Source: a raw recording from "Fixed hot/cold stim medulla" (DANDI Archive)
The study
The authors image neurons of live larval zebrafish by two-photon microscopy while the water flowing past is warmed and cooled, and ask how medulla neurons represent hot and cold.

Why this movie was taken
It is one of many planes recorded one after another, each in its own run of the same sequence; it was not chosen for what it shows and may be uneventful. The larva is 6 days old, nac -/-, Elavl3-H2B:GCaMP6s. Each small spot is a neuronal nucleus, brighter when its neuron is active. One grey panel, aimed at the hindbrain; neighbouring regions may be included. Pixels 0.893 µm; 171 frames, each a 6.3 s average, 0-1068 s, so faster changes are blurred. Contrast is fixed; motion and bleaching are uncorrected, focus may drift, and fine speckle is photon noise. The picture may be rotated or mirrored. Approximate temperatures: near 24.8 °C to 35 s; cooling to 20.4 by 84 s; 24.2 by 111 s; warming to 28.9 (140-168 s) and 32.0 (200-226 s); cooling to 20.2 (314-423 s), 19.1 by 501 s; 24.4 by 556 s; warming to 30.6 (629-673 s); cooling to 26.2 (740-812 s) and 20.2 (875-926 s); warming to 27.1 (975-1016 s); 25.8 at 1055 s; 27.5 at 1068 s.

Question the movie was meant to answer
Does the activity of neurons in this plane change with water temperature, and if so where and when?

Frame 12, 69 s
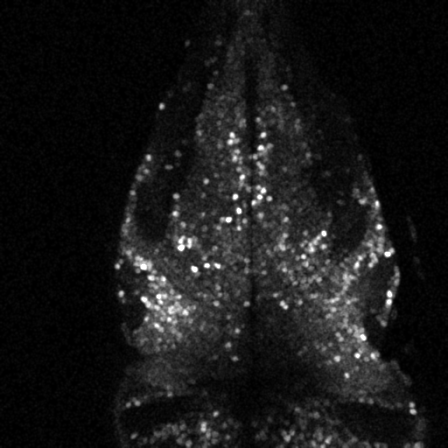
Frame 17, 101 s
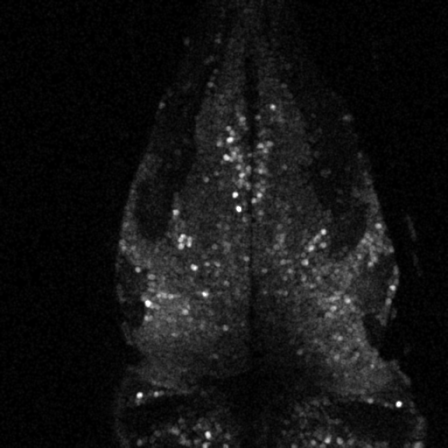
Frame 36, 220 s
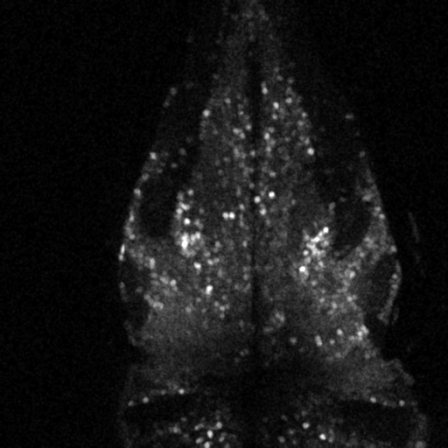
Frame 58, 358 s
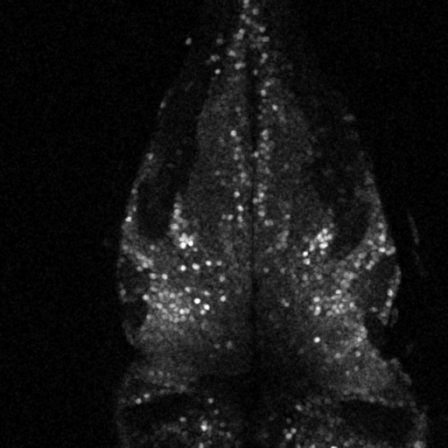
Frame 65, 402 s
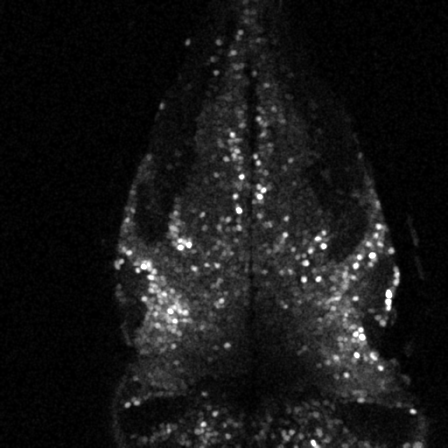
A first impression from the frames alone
A medial pair is bright in both cold and heat and faint near neutral: a possible U-shaped signal of distance from comfortable temperature. Seen: a closely apposed pair stands out in the first cold (57-88 s), is missing at 101-182 s, is bright in hot water (about 207-333 s), faint at 358-402 s, very bright in the second cold (427-515 s), and missing at 547-635 s. It is faint to moderate in the second warm period and the cooling from it (729-792 s), missing at 823-880 s, bright in the third cold (911-974 s), and gone by 993 s. My notes treated the hot pair and the cold pair as separate events, but their positions match to within a few micrometres, about the size of the warm-cold shift of the brain. Inference: if it is the same pair, it reports thermal discomfort or salience rather than heat or cold, and would be among the few nuclei (13 of 326) raised in both. Against this, the hot response appears late in the first warm period and is weak in the second, and two different pairs could enter the plane at two depths.

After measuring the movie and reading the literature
Two adjacent medulla neurons active in cold and heat
In one recording of one zebrafish larva, two neighbouring hindbrain neurons switched on in all three cold periods and both hot periods and were nearly silent at neutral temperature, but in heat they came on late and stayed on while the water cooled, so they do not simply measure distance from a comfortable temperature.

What is untested comes first. There is no tail record, structural label or held temperature step, so why these cells respond is not known. What was seen is narrower: 2 cells, in one recording of one fish, active in 5 of 5 thermal extremes.

The first reader asked whether a pair of nuclei seen in cold and a pair seen in heat are the same. They almost certainly are. The brain moves about 3 px along each axis between heat and cold; once this is removed both nuclei return within 0.7 px, a remainder shared by the surrounding tissue. They rise five- to nine-fold in cold and, averaged over each hot window, two- to six-fold in heat, while 40 surrounding nuclei hardly change (median 1.03 and 1.05 times neutral). The timing is specific: shifting the traces by more than 3 of 168 frames abolishes the pattern. The pair is not clearly resolved at neutral, so a change of depth is unlikely but not excluded.

The biological reading needs changing. A V-shaped function of temperature fits far better than a straight line (R² 0.84 and 0.71 against 0.19 and 0.10). But the cells are silent at about 29 °C after the first warming step and half active at 29-27 °C when cooling from the hot plateau; in the second heat they start some 40 s after the plateau is reached. This is not a plain readout of distance from comfort.

Two causes remain about equal. Cold and hot pathways may converge, as in broadly tuned neurons of mouse insular cortex, whose warm responses are also delayed and sustained (PMC9946826); against this, the hot population alone explains almost nothing of the pair. Or both extremes evoke a motor or arousal state; the medial cell partly rose in a global event after motion blur at neutral temperature, but a crude state proxy does not follow the pair.

Several results speak against a wider claim. Cells raised in both extremes are no commoner than chance overlap (10 seen, 12.6 expected). Apparent clustering near the midline in two other planes of this fish is not robust. In two other fish, 0 of 163 and 0 of 164 paramedian nuclei passed the main test, depth unmatched.

Could processing have produced it? The 6.3 s averaging hides single swims and blurs bursts, so it limits the motor test but cannot create slow epochs lasting 40-160 s. Display clipping flattens cold peaks, so cold and hot amplitudes cannot be compared. There was no projection over depth, and the whole run was used.

The record holds no such result, and I found no source paper. What is left as new is a history-dependent response to both extremes in two larval medulla neurons.

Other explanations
1. Different cells entering the plane at two depths (about 0.07). Against: two spots with the same spacing return within 0.7 px and neighbours match; in-plane shift is opposite in heat and cold, which makes disappearance only at neutral unlikely (inference on depth). For: the pair is not clearly resolved at neutral. Needs a structural label; cannot be run.
2. Focus or motion artefact (about 0.03). Against: 40 surrounding nuclei barely change (median hot/neutral 1.03, cold/neutral 1.05; none rises over threefold in heat, one in cold); correlation with sharpness -0.14 and with shift -0.18 over the run. Against my reading: within cold 2 the correlation with shift is -0.55, though there the signal is near saturation.
3. Motor or arousal state (about 0.4). For: late variable heat onset, bursts, and partial activation of B at 584 s. Against: 103 non-thermal nuclei taken as a crude state proxy correlate only 0.22 with B overall and negatively within epochs (-0.36, -0.18, -0.33). Neither this nor image motion replaces a tail record.
4. Convergence of cold and hot channels without a valence meaning (about 0.4). For: cold plus hot beats cold alone. Against: the hot population (8 nuclei) alone explains only 0.00-0.04.
5. Random overlap of common cold cells with scarcer hot cells. Plane-wide overlap is not above chance: 10 nuclei seen, 12.6 expected (95% range 7-19); the other movies are likewise at or below expectation. This favours an ordinary overlap of responses over a dedicated class.

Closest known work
Nearest, PMC9946826 (opened by passages): mouse posterior insular cortex. Same: single neurons respond to both cooling and warming ('broadly tuned'), with delayed, sustained warm responses also in those cells. Differs: mammalian cortex, skin stimulation. Left as new: the same kind of response in two larval zebrafish medulla neurons, with strong dependence on thermal history.
PMC5025543 (opened by passages): larval zebrafish. Same: heat and cold both raise dark avoidance. Differs: behaviour and cortisol (not raised by heat), no neurons.
PMC13121368 (opened by passages): another topic; cites Palieri et al. 2024 for the preoptic area contributing to navigation from deviations from optimal temperature. Same: deviation-from-optimum idea. Differs: preoptic, not medulla; the original was not opened.
Not opened, seen in search only: PMC6134141 (hindbrain activity during swimming).

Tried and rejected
Rejected: different cells at the extremes, brightness driven by focus, pure instantaneous V-shaped coding, an enriched plane-wide class (10 seen, 12.6 expected). Rejected after checking: a localised bilateral group, because the box result is not robust to threshold or to removing possible duplicates. A dT/dt term improved fits only slightly (A 0.84 to 0.86, B 0.71 to 0.76). Correlating other planes with the pair's trace also picks cold-only cells, so I relied on the five-epoch test. The third nucleus (226,240) passes but is weak in heat (2.5 and 1.4 times neutral). The first registration call failed on a software argument.

